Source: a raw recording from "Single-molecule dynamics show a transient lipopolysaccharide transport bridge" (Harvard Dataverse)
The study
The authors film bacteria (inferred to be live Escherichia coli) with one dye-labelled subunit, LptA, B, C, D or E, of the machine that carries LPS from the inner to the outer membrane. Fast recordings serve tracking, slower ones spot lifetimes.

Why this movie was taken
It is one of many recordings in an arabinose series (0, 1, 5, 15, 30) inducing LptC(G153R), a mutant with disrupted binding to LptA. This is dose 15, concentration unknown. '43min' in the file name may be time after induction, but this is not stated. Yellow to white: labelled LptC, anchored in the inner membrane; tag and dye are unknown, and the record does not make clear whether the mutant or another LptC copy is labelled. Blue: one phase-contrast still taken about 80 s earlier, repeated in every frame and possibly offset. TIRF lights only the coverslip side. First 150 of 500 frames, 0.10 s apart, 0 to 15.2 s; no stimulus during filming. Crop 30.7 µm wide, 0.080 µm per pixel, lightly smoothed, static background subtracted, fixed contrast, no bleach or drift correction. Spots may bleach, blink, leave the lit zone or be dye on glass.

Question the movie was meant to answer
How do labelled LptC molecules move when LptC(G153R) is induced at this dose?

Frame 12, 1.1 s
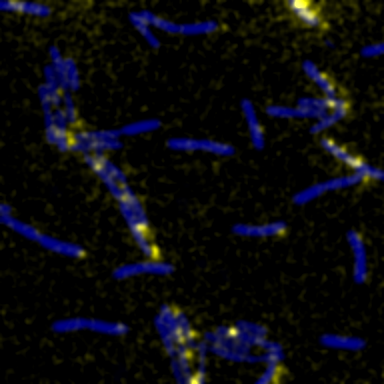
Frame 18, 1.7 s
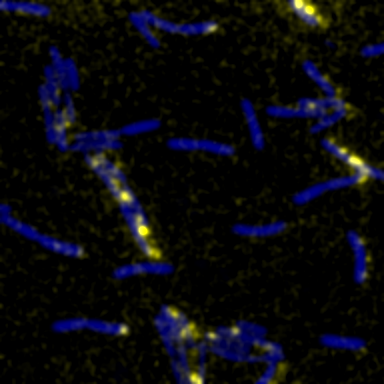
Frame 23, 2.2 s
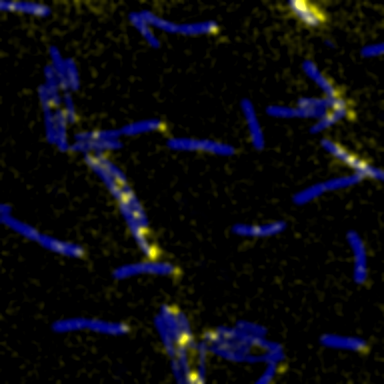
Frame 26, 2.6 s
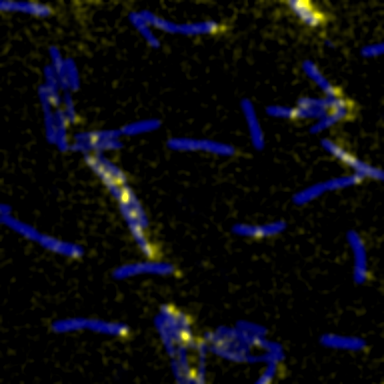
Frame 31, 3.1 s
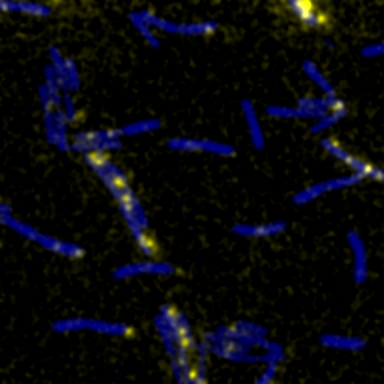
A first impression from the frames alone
The tightest LptC site lies close to the midpoint of the elongated cell or pair, where a division site or two abutting poles would be. Seen: one site stays occupied in nearly every frame, with a spread of about 0.1 µm, and its brightness rises and falls. By eye it lies about halfway between the visible ends. The notes call it mid-length but do not consider a septum. Inference: LptC may be held where the envelope layers are drawn together or remodelled during division, or at the junction of two cells, rather than at a randomly placed bridge. Several molecules may share or exchange at the site. Dye under the cell, or an LptC cluster without a bridge, remains possible. One end overlaps a cluster and the cell image is offset, so the true midpoint is uncertain.

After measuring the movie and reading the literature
Long-lived LptC spot beside a two-cell junction
One labelled LptC spot persists for 15 seconds about half a micrometre from where two bacteria meet end to end, but 61 of 64 cell junctions in six movies lack such a spot and a dye stuck to the glass could look the same, so a link to cell division is not shown.

LptC is the inner-membrane anchor of the bridge that carries LPS outwards. When it docks to the rest of the bridge it should stop diffusing, so a spot that stays put invites the question of where docking happens. The first reader noticed that the tightest LptC site lies near the middle of an elongated object and suggested a septum or abutting poles.

The needed tests for that idea, a septal or membrane stain, an outer-membrane partner and bleach steps, cannot be run on these data. The one that can, a survey of other junctions, gives no general support.

The spot is real: it is present in 96% of frames at one place, while no other place in the crop exceeds 45%. It lies at about 45% of the object's length. The reader's alternative of a pair is right, for phase contrast shows two cells end to end. The site is near the gap but probably not on it, 0.46-0.78 µm away under plausible registrations, towards the upper cell. The phase still was taken 80 s earlier and is displaced by more than half a micrometre, so this carries about 0.3 µm of uncertainty.

Across six movies, 2 of 64 picked junctions have a comparably persistent site, this one and one in other3; a third (other4) is weaker at 0.61, and 61 are empty. Median occupancy does not differ from other points in cells (0.21 versus 0.23, p = 0.19). Counted the other way, 2 of 8 persistent on-cell sites lie within 0.64 µm of a picked junction, with 0.38 expected (nominal p 0.056). At 0.80 µm it is 3 of 8, with 0.55 expected (p 0.018), but two of these share a junction and one prompted the question. A rare association is not excluded.

Whether the spot is held LptC is also open. It wanders by about 0.2 µm and flickers slowly, unlike the clearest off-cell stuck spot. That looked like evidence against a stuck dye. It is not: fixed spots implanted in the same cells, with mobile LptC passing around them, gave similar spread, flicker and apparent shift. Saturation prevents counting molecules.

In the literature, LPS is inserted at the E. coli division site and along the cylinder but not at finished poles (PMC11898776), and LptC itself sits at the constriction in Brucella and Agrobacterium (PMC9938171). An E. coli LptC focus at a division site would be plausible and unsurprising. The source paper could not be read.

Seen: one persistent spot near one cell junction. Untested: its identity, its cause and any role of division.

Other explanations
1. Dye or labelled aggregate stuck to the glass or cell, about 35%. For: persistent off-cell spots exist in other2, other5 and other6. I added a fixed spot, with 15% random flicker, at nine places along the same cells: spread 72-149 nm per axis, autocorrelation 0.55-0.81 at 0.1 s, apparent shift 39-194 nm. The real site (116 x 93 nm, 0.65, 215 nm) matches, its shift only just above the range. So the contrast with the clean off-cell spot (38-39 nm, autocorrelation about 0) does not argue against a stuck label. Against: no persistent off-cell spot was found in the main movie.
2. LptC held at a late division site or new pole (first reader's idea), about 12%. For: two cells end to end, similar layout in other3, and published LPS insertion at the E. coli division site. Against: offset of about 0.4-0.8 µm and 61 of 64 junctions empty; sparse labelling cannot exclude rare binding.
3. LptC cluster in an abnormal cell, about 10%. For: only the cells of this line in the bundle are bright, and the other3 sites are also in unusually bright cells. Untested.
4. Overlap of two pole membranes, or crowding by mobile molecules, about 3%. Against: elsewhere along the same cells the 10th-percentile peak is 18-53, against 114-131 at the site, and other junctions do not show it.
IMAGE PROCESSING: projection cannot create the persistence, since the spot is found frame by frame. TIRF projection cannot separate cell from glass. Smoothing, 2x enlargement and clipping broaden the spot and prevent counting; the spot-rich crop and the 150-frame excerpt select bright cells and hide later bleaching. The single early phase still limits the position.

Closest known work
Nearest opened: PMC11898776 (passages). E. coli; new LPS appears along the cylinder and at the division site but not at formed poles, while LptD-Halo is present all around the periphery. Same: organism, pathway, division site. Differs: bulk LPS, no LptC, no single-site dwell.
PMC9938171 (opened at passages): LptC and LptF of Brucella abortus and Agrobacterium tumefaciens sit at the new pole and at midcell or constriction. Same: LptC at division sites. Differs: polar-growing species, population localisation.
PMC8620860 (abstract only): BAM enriched at midcell in E. coli. Different machine.
PMC5147803 (abstract only): confined mobility of TonB and FepA in E. coli. A kind of motion, not a location.
PMC10842706 (source, could not be opened).
Left as new: only one persistent spot of labelled LptC near, not shown to be at, a cell junction in E. coli.

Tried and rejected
An automatic skeleton-based junction finder was discarded because it missed the known main-movie junction; junctions were re-picked by eye from phase-only images. The picks were not truly blind, since overlays had been seen earlier, and dense clusters were under-sampled. In a check two of three statistics failed on missing values and are not used; occupancy was rerun with all cell-axis points in a check. My earlier argument that the wander and slow flicker speak against a stuck label was withdrawn after the implant test. The comparison with spots in dim cells used a threshold near noise, so I infer no molecule number. Registration scatters too much to place the junction better than about 0.3 µm.

